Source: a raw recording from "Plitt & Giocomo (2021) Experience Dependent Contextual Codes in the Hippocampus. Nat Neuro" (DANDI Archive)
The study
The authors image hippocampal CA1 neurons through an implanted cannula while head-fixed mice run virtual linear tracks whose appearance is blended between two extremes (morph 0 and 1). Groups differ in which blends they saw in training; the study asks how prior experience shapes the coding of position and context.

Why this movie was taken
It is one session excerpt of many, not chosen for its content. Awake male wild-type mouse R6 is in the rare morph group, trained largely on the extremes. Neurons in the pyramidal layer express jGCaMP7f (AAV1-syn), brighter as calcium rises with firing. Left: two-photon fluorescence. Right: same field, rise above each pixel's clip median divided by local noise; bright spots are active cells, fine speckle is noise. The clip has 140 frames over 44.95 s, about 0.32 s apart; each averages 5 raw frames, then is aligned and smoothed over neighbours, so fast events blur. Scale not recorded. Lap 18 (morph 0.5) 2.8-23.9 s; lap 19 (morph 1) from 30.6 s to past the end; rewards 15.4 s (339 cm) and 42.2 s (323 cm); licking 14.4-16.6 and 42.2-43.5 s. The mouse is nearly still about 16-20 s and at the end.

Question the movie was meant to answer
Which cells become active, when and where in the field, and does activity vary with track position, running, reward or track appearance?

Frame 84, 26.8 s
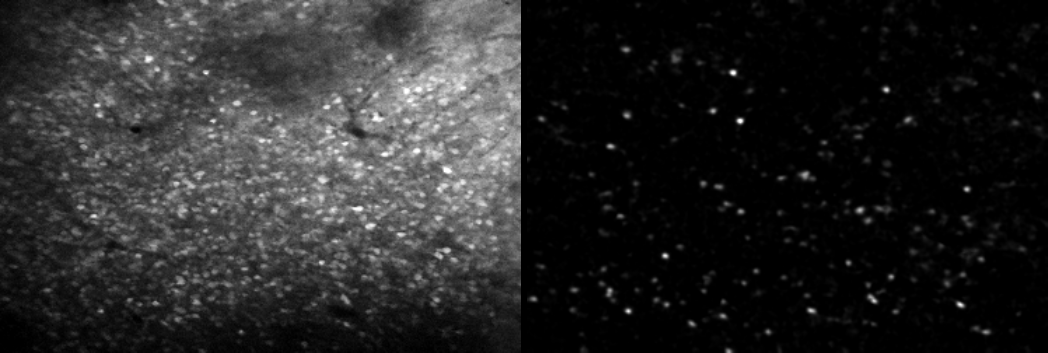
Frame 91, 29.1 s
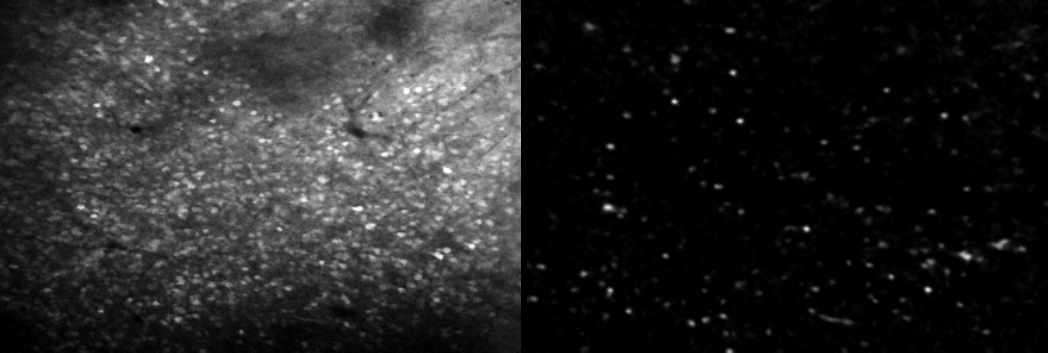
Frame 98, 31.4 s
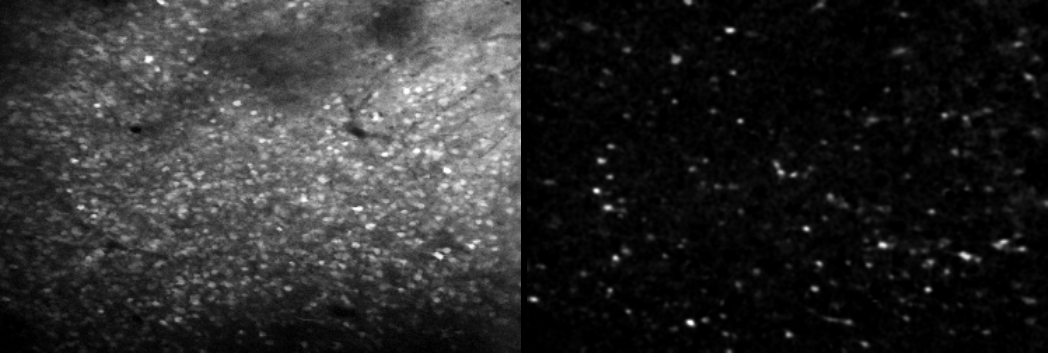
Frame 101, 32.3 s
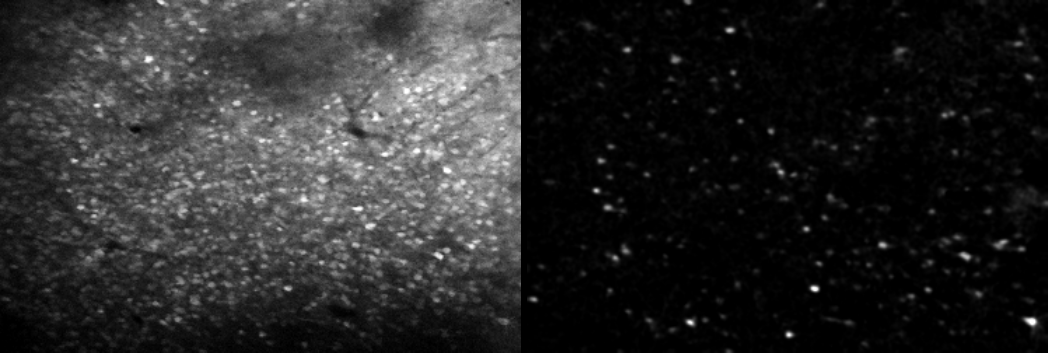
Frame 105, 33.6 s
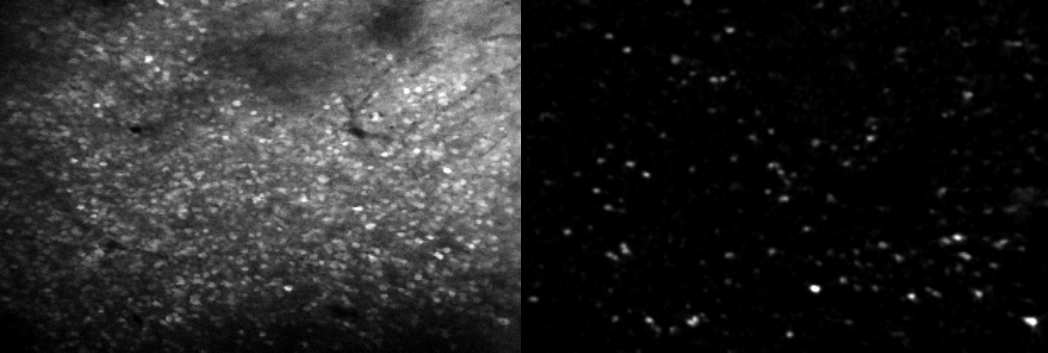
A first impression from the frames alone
Part of the lap-entry ensemble returns about 28 s later, before morph 1 is shown. Shown: by the notes' count, 14 cells rose around both track entries (0.3-4.5 s and 27.2-32.5 s) against 4.5 expected by chance, and several had been silent through late lap 18. Most of the returning cells start before lap 19 entry at 30.6 s, so morph 1 cues cannot have started them. Inference: the cells may code the between-lap stretch, anticipation of the track start, or a fast-running state that is indifferent to morph, while the codes farther along the track diverge. A pre-track ensemble shared across contexts is not described in the background. Fast running at both times is a confound.

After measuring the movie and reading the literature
A between-lap cell group returns before another lap
In one mouse, 19 of 26 hippocampal cells that switched on in the gap before one virtual lap were mostly quiet during that lap and switched on again in the gap before the next, differently decorated lap, and many of the same cells were gap cells in a second recording session of that mouse.

What cannot be settled comes first. The clip holds two gaps, the first cut to 2.8 s, so I could not align activity to lap exit or a screen event, sort gaps by previous track, or match speed within gaps. What the cells encode is therefore untested.

CA1 cells typically fire at particular places, and different environments recruit different cells. The first reader noticed cells returning around two lap entries. That is real: 12 cells rose in both of the reader's windows against 5.6 expected. 'Lap-entry ensemble' is the wrong label for most of them. Using the gaps themselves, 19 of 26 first-gap cells returned against 5.0 expected, and all 19 began before lap 19 appeared, so morph 1 cues did not start them. Shifted events gave at most 11 in 2,000 draws; at the strictest threshold only 3 of 8 returned, not significant. The group is not closed: 59 of 78 second-gap cells were not seen rising in the truncated first gap. A small entry-locked part exists too (3 of 13).

A second session of this mouse repeats it: 31 of 36 cells against 6.0. The sessions image overlapping tissue. Of 117 matched cells, 17 were gap cells in both against 4.9 expected; 72 wrong registrations gave at most 3. Averaging five frames and smoothing blur onset times by a few tenths of a second, and excerpting truncates the first gap; neither can create the same-cell return. The median-based display panel helped choose ROIs but did not supply the traces. Frame brightness partly coincides, but also rises at 16.5 s, when most of these cells are dark.

Fast running alone is unlikely: the cells had 1 of 41 events in fast on-track bins, other cells 117 of 450. Anticipation of entry stays open. Onset leads differ (1.3 and 3.4 s), but peaks lie near entry both times.

Matched parts of laps 18 and 19 shared cells only at chance (11 against 9.4; 9 against 10.6), whereas the same test found 25 of 32 shared between morphs 1 and 0.75 in the other session. So the gap group returned while on-track cells differed. Against a general claim: lap 17's morph is unknown, early lap 18 slightly resembles a morph 1 lap of the other session, three other mice gave mixed results, and a different field of this mouse gave 0 of 7.

The source paper could not be opened. The nearest paper opened, PMC12229899, analyses activity in a grey teleport period, so between-lap activity is of a known kind; the cell-matched group across diverging laps is what remains.

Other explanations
(a) Fast-running state, 0.07 as the sole cause. On-track bins at 30 cm/s or more held 1 of 41 events of the returning cells against 117 of 450 of the other cells in the main movie, and 0 of 64 against 44 of 554 in rec_15970567. Caveat: the returning cells are chosen for gap events, which lowers their on-track share; speed inside the gap is uncontrolled.
(b) Anticipation of lap entry, 0.3 as a contributing component, not excluded. For: activity peaks near entry (+0.1 and -0.5 s main; +0.1 and +0.5 s rec_15970567). Against: onset lead is 1.3 then 3.4 s in main, 1.5 then 2.7 s in rec_15970567, and the best population lag is shorter than the entry lag (25.5 against 27.8 s; 36.2 against 37.1 s). Both comparisons are weakened because the clip cuts off the first gap, and the correlation at the entry lag is nearly as high (0.17 against 0.21; 0.34 against 0.37).
(c) Time or distance since lap exit: untested.
(d) Response to screen change or blank display: untested; most shared cells start well after exit, so not a simple exit flash.
(e) Optical artefact, about 0.02 (axial shift, light, motion). Frame brightness rises near 3.9, 27.8 and 31.7 s, which partly coincides, but also at 16.5 s, when most of these cells are dark. Residual lateral shift is 0.05 px or less. The same cells recur in a session displaced by 59 x 40 px.
(f) Chance or duplicate ROIs: unlikely.
(g) Code for the track just left: rec_15970527 and rec_15970314 fit, rec_15970464 does not. Unresolved.

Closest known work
Nearest opened: PMC12229899 (Sosa, Plitt & Giocomo 2025; passages read). Same: two-photon CA1 imaging in VR mice, same laboratory, a grey teleport period of variable length between laps, with activity analysed throughout it (Extended Data Fig. 5 is cited in the text; not seen). Reward-relative sequences extend sparsely into the teleport; 8.4% of place cells are track-relative across two environments. Different: the question is reward-relative coding. What is left as new: a between-lap group, matched cell by cell between two sessions, and returning between two laps whose on-track cells overlap no more than chance. The passages read do not test this.
PMC8137926 (passages read): VR laps with a 1.5 s pause; no pause analysis in the passages found.
PMC4400414 (search opening only): repeated compartments can have repeated fields.
Start-box-anchored place cells in rats: recalled only, a lead.

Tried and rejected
Global-regressed derivative correlation gave blocky artefacts and an unimpressive lap-entry block (93rd percentile) in the main movie; replaced by discrete rises. Repeated order within the gap: rho 0.15, n.s., in main; 0.45, p=0.01, in rec_15970567; not claimed. Previous- or next-morph rule in other mice: inconsistent. First-second-after-exit cells matched across sessions: 0 shared of 5 and 6, 0.26 expected, uninformative. Cells shared between the two reward and stopping periods (15 against 7.2, p=0.002) were not pursued.

